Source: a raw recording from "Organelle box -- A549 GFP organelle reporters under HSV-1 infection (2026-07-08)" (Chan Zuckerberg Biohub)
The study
Live A549 human lung adenocarcinoma cells, each well carrying one GFP-tagged organelle marker, are left uninfected or infected with mCherry-tagged herpes simplex virus 1 (HSV-1) at MOI 3 and imaged on a spinning-disk confocal.

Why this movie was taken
It is one of 21 infected fields (wells B5, C5) with this marker; 14 uninfected fields (wells A5, D5) are the controls. It was not chosen for what it shows. Four panels show one field in well B5. Top left: GFP-ATP1B3, a plasma membrane marker, as a maximum projection that may not span the cells' whole depth. Top right: label-free phase, one plane. Bottom left: the virus's mCherry, which fills infected cells, one plane. Bottom right: Hoechst (DNA), one plane. There are only 7 frames, at 0, 3, 6, 9, 12, 15 and 18 h after virus was added; cells can move, divide or detach unseen between them. Scale 0.351 µm per pixel. Fluorescence is shown with gamma 0.7 and fixed contrast, and the brightest parts can saturate. Bleaching, drift and focus are not corrected. Fields of one well may overlap and are not independent replicates.

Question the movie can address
Do the ATP1B3 signal, cell shape, nuclei and viral mCherry change over 18 h after virus is added, and if so, when and in which cells?

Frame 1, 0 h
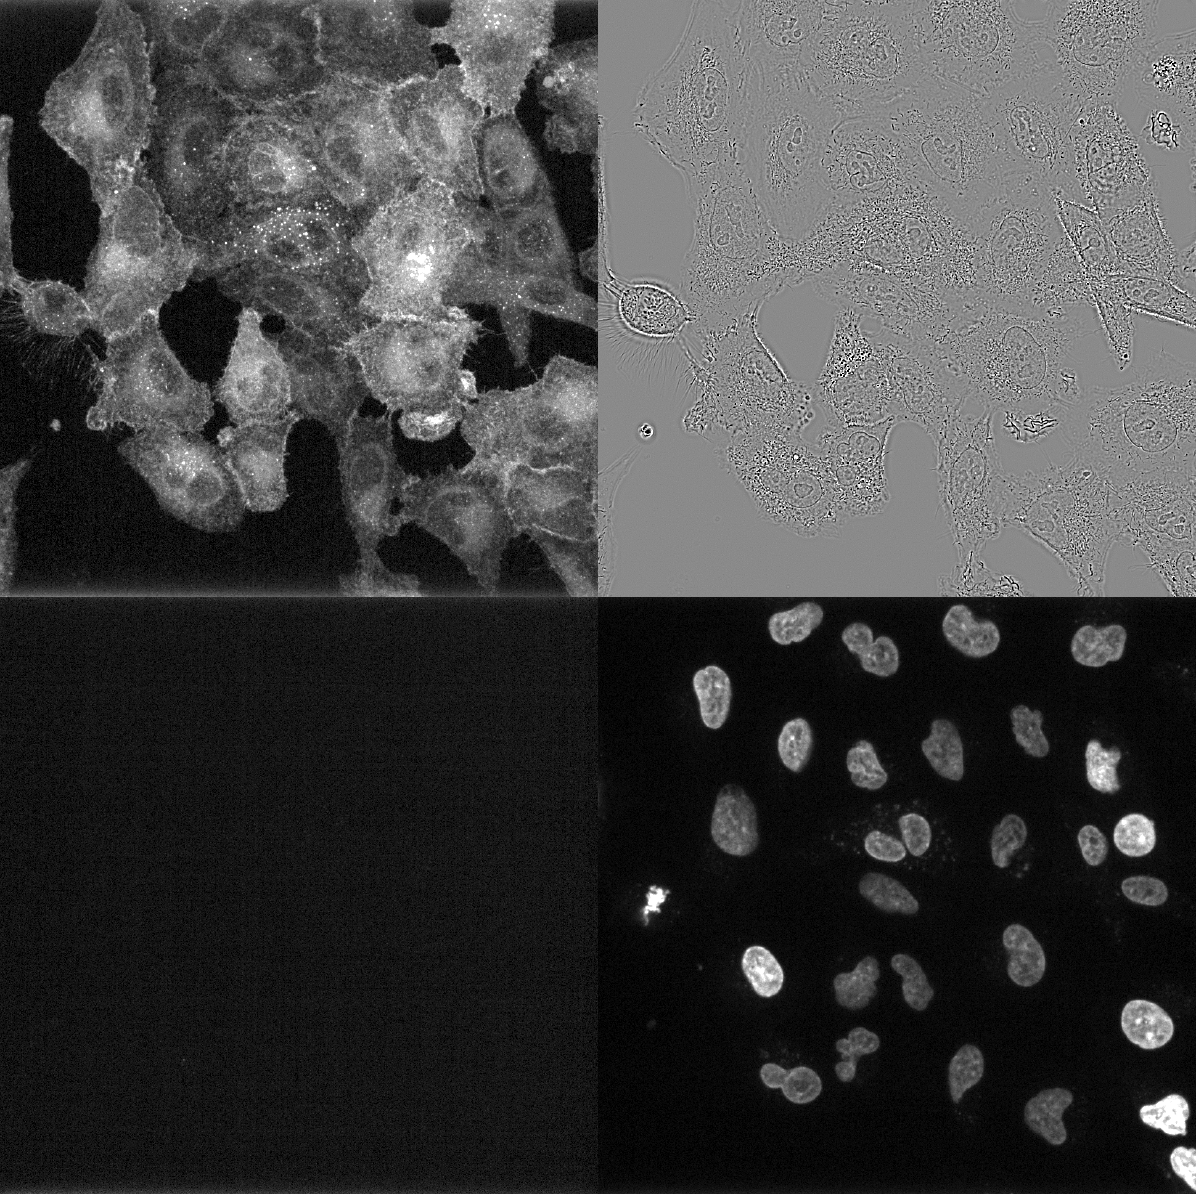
These A549 lung carcinoma cells carry GFP on ATP1B3, the β3 subunit of the Na⁺/K⁺-ATPase. From other work, the β subunit helps the catalytic α subunit fold, leave the ER and reach the plasma membrane, where the pump maintains the ion gradients; some of it cycles through endosomes. HSV-1 fuses with a host membrane, sends its capsid to a nuclear pore, and then transcribes and replicates its DNA in the nucleus. The experiment asks whether this takeover alters the pump-bearing membrane, cell shape and nuclei. At MOI 3, about 95% of cells should receive at least one infectious unit if uptake is random.

At 0 h the cells show no viral expression: mCherry is at background, though this cannot exclude virus already bound. Most cells are flat and spread in a patchy sheet, with ATP1B3 outlining borders and fine edge protrusions. Perinuclear patches and puncta are probably Golgi and endosomes or lysosomes; one binucleate-looking cell is rich in puncta, with Hoechst specks nearby. Tag level varies between cells. Several nuclei are lobed or fragmented, so irregular shape predates infection here. At the sheet's edge, a rounded cell with compact, intensely stained chromatin and radiating retraction fibres is probably in mitosis.

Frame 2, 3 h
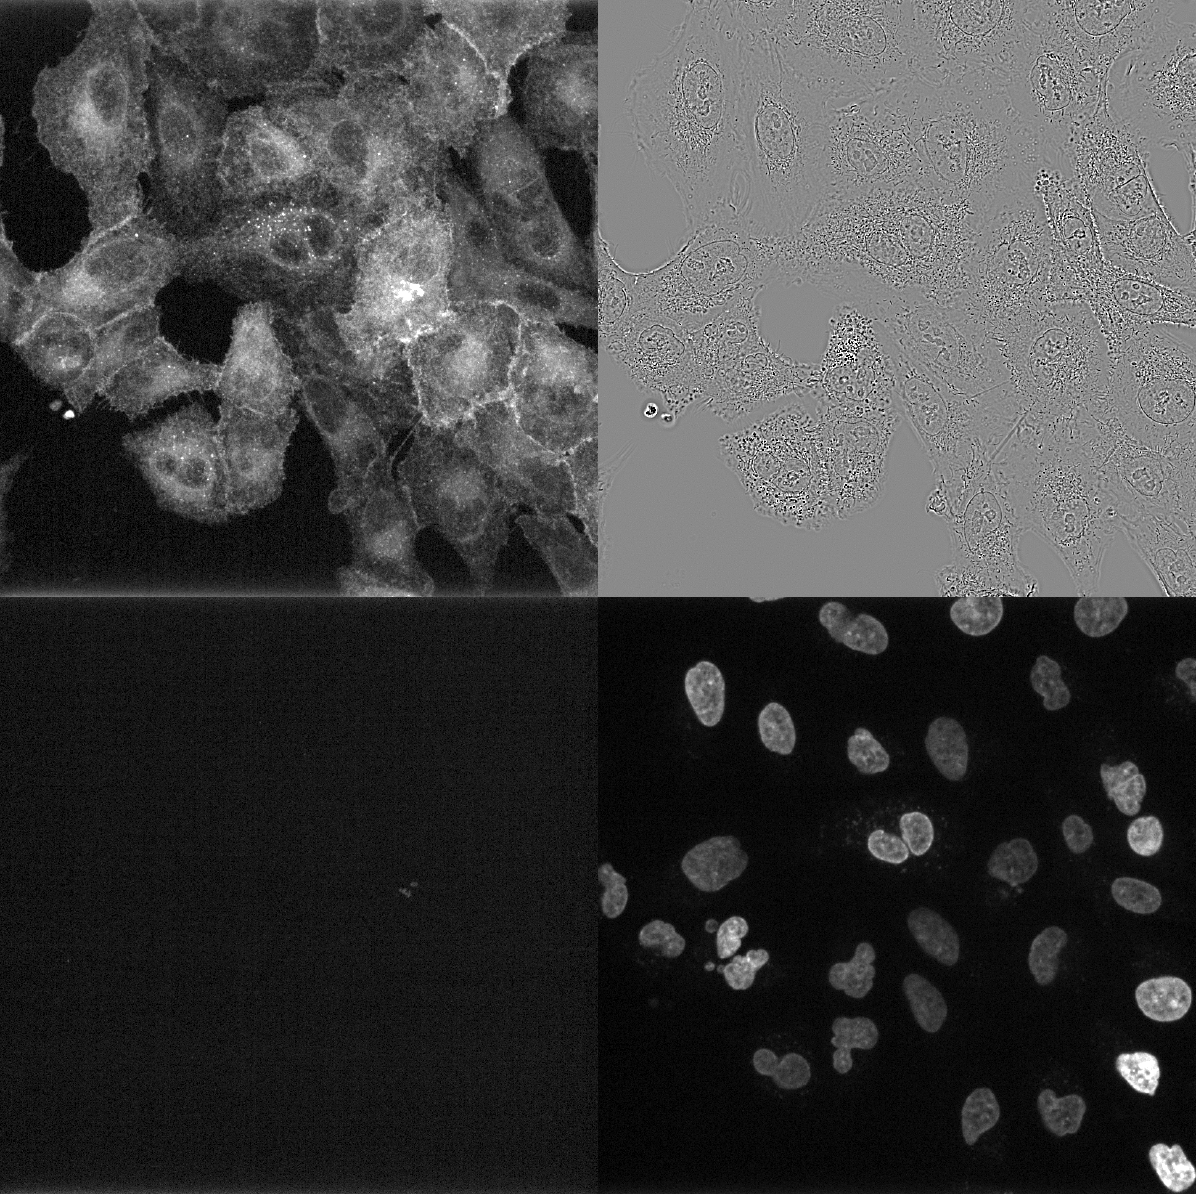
The A549 cells still behave like an uninfected, dividing sheet at 3 h. No cell is filled with mCherry, so viral reporter expression is undetectable; from other work, HSV-1 immediate-early transcription can already be under way by now. The few faint mCherry specks lie over the brightest perinuclear ATP1B3 patch. They could be autofluorescence, bleed-through or virus in endosomes, and do not show a productive infection.

The probable mitotic cell is gone from the sheet's left edge, where spread, lobed-nucleus cells now sit, supporting mitotic exit. Just inward, one intensely stained nucleus has apparently given way to two irregular nuclei with small DNA bodies beside them, probably daughters of a second, faulty division with micronuclei. Migration could also explain the new neighbours.

ATP1B3 still marks borders and edge protrusions, several contacts having been rearranged. The binucleate cell keeps both nuclei, but its ATP1B3 puncta are fewer or dimmer, perhaps through endosomal turnover or a focus difference.

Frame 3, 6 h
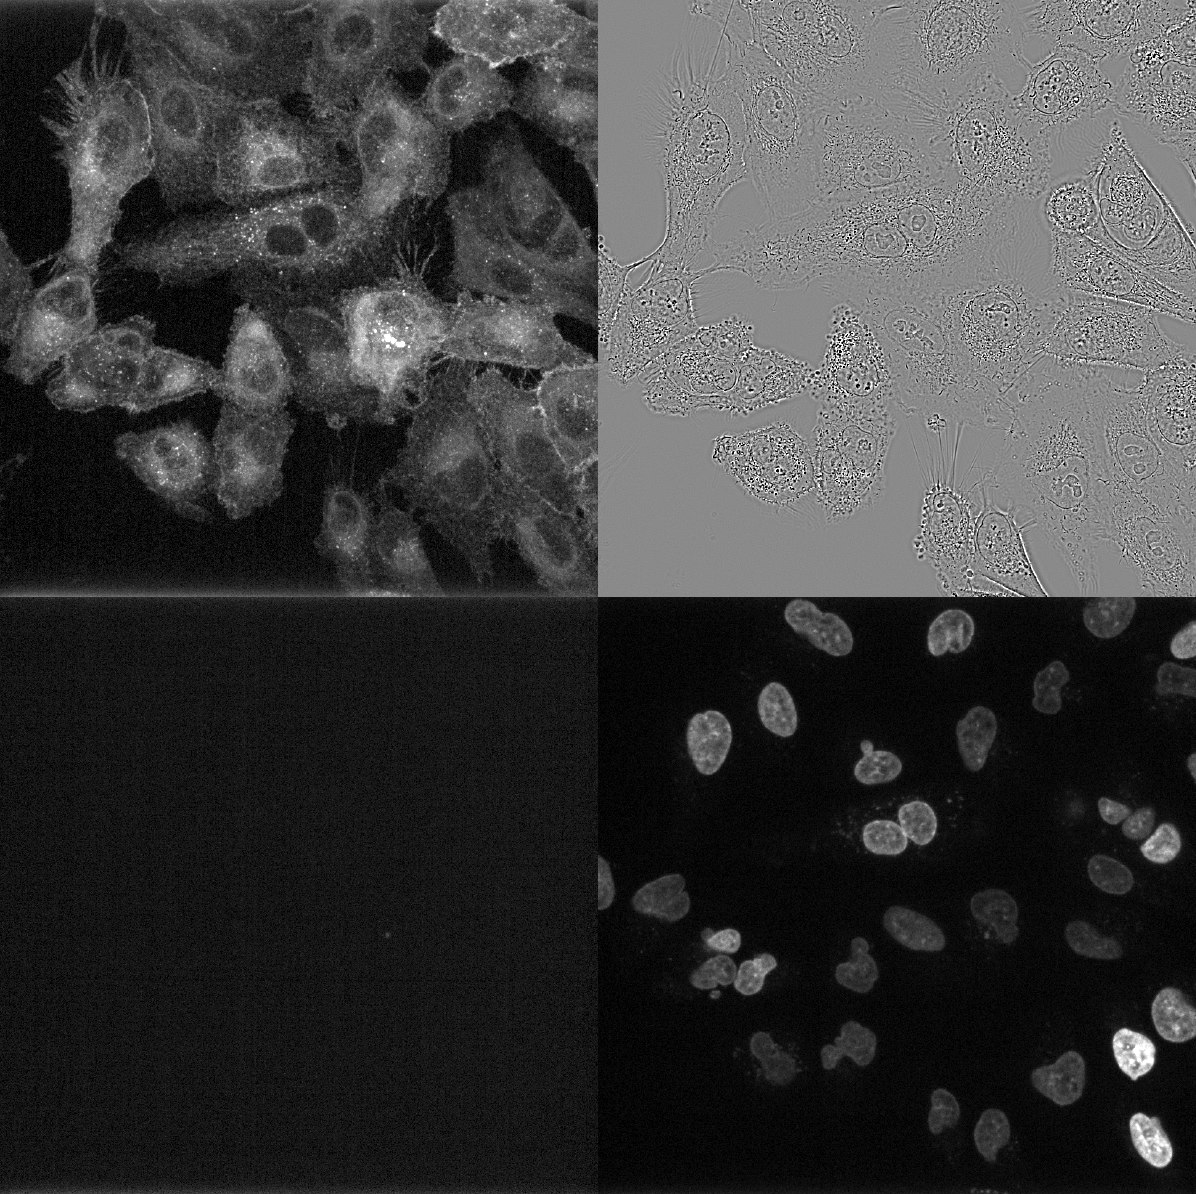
The sheet starts to loosen between 3 and 6 h: several A549 cells pull in their margins and lose contact with neighbours, although the covered area has not yet fallen. The cell with the strongest ATP1B3 signal has drawn in from a broad, flat shape to a compact one, leaving long retraction fibres where its membrane still adheres. The cells at the lower edge also contract, trailing thin tethers, and some bright borders break up as gaps open. This probably reflects actomyosin contraction and weakened adhesion.

ATP1B3 itself dims by about a quarter across the cells, more than the 9–16% in two uninfected fields, so the pump marker falls before any reporter appears.

On the right, a spindle-shaped cell appears to have become small and round, with only a faint, out-of-focus nucleus, so it may be lifting off.

mCherry remains undetectable apart from a speck over the same perinuclear patch. Over this interval the uninfected fields keep spreading and closing gaps, which favours an effect of virus exposure over ordinary motility or imaging stress, though wells may differ in other ways. Nuclei show no consistent change, and the binucleate cell's ATP1B3 puncta persist, arguing against lasting endosomal loss.

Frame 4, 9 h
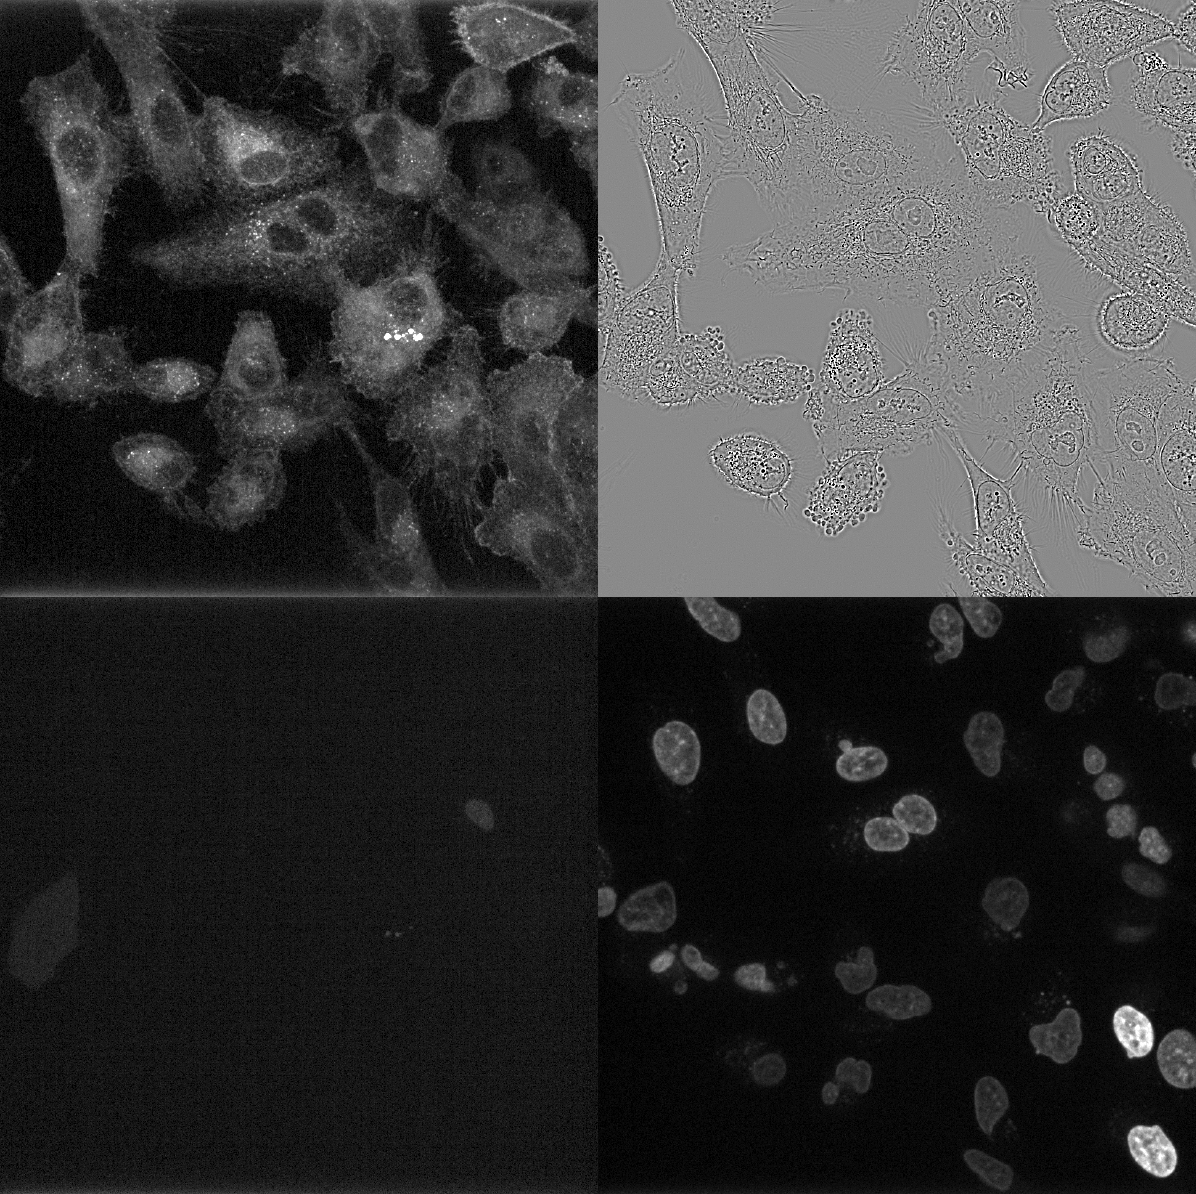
Viral reporter expression becomes visible between 6 and 9 h, in only two cells. Faint mCherry fills a spread cell at the sheet's left margin and the small round cell on the right, which the 6 h note suggested might be lifting off; it is still in place. Its rounding came before detectable mCherry, so early infection may have caused it, but one cell cannot show this. Onset varying between cells could explain why the others remain dark; in Vero cells at MOI 5 it differs by more than 3 h (PMC5671993), and dark does not mean uninfected. The spread positive cell keeps its outline, but its ATP1B3 is somewhat dimmer and its Hoechst turns patchier, with pale areas and a faint edge, possibly the first displacement of host chromatin.

The strongest ATP1B3 cell respreads, so its earlier contraction was reversible, while its perinuclear signal resolves into large puncta, probably endolysosomes. The mCherry specks still overlie these, favouring bleed-through or autofluorescence.

Reporter-negative cells also change: one at the lower edge is heavily blebbed, and another on the right has rounded up, its DNA only a dim band, fainter than interphase nuclei and so probably a nucleus leaving the focal plane. Shape change does not track mCherry. ATP1B3 falls by another quarter across the cells, while two uninfected fields hold steady.

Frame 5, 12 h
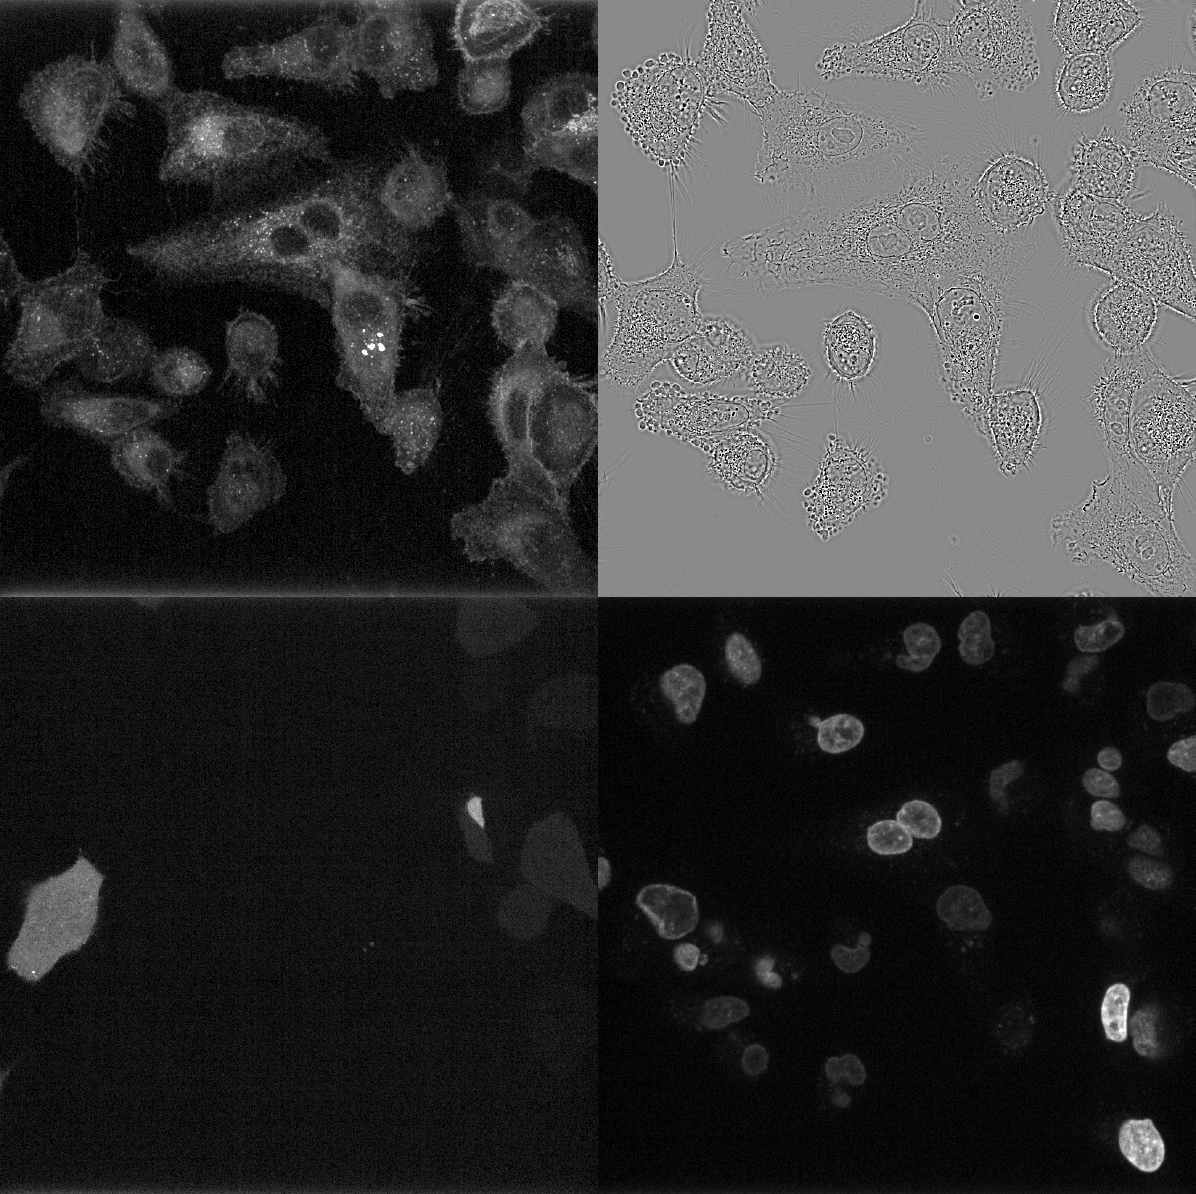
Viral gene expression now strengthens in the first positive cells and appears in others. Between 9 and 12 h the spread cell at the left margin fills strongly with mCherry, its nucleus enlarges (about 280 to 330 µm² in this plane) and its Hoechst becomes a clear peripheral rim around a paler interior. This probably reflects viral replication compartments pushing host chromatin outward, as known from other HSV-1 work (PMC6832731). It stays attached and keeps an ATP1B3 border and puncta, but its broader ATP1B3 signal halves. The small positive cell on the right brightens while its filled area shrinks in this plane.

Several cells, mostly in the right-hand part of the sheet, turn faintly positive. Staggered primary infection is the simplest explanation; local spread would have to be unusually quick. One is the cell that had rounded with its nucleus out of focus; it is still round, so its rounding came before detectable reporter.

Reporter-negative cells also retract, and the sheet now visibly loses area. A long cell at upper left becomes compact and heavily blebbed, leaving a thin tether; the strongest ATP1B3 cell narrows again. Both spindle cells at the lower edge have left the field or detached. Two uninfected fields keep filling their gaps instead, so early infection or another effect of virus exposure is likelier than general imaging stress.

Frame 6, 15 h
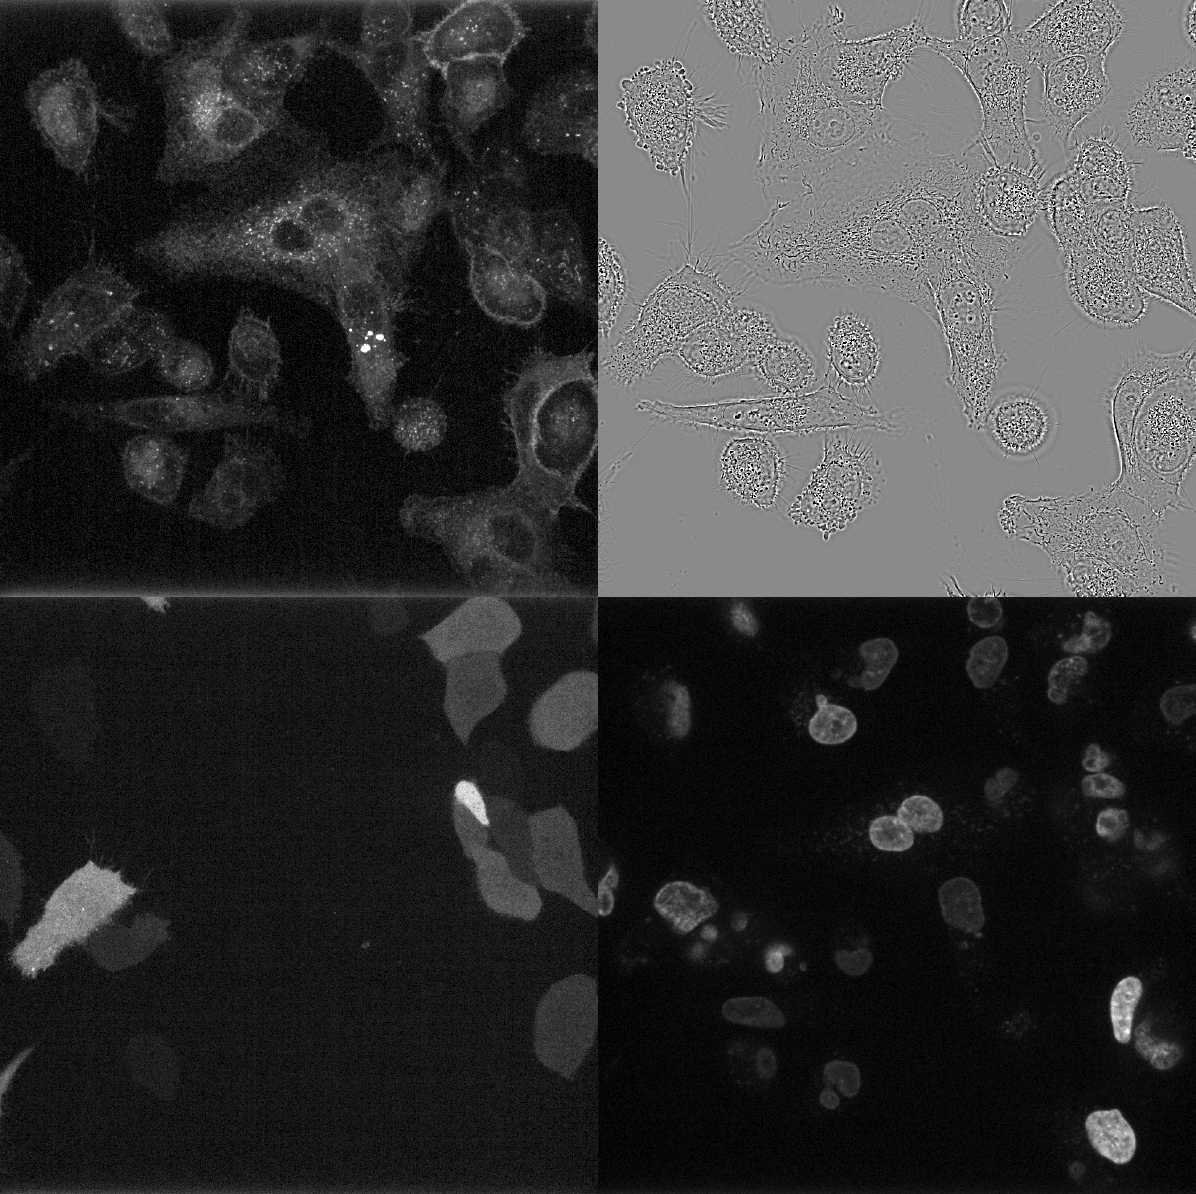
Viral expression now advances across much of the sheet, cell by cell, and reaches about half of the cells whose nuclei are in focus. The right-hand cells that were faint at 12 h brighten clearly. The small cell remains brightest and its filled area more than doubles, so its shrinkage at 12 h did not last or partly reflected focus. mCherry becomes clear in a large cell at the lower right and, faintly, in several on the left. One of these is the upper-left cell that had already contracted and blebbed, so its shape change preceded detectable reporter, as in the small cell on the right. The large binucleate cell and the strongest ATP1B3 cell stay dark.

Chromatin looks patchier in several positive cells, consistent with viral remodelling. The first strongly positive cell's nucleus is now mottled, so the rim seen at 12 h was not a stable endpoint; a shifted focal plane could contribute.

Positive cells still hold ATP1B3 at their borders, but the signal across cells keeps falling. It is as dim in reporter-dark areas as in positive ones, so the loss does not track visible expression. Reporter-dark cells diverge: a blebbed one at the lower edge respreads into a spindle, while another rounds up almost completely, probably losing adhesion.

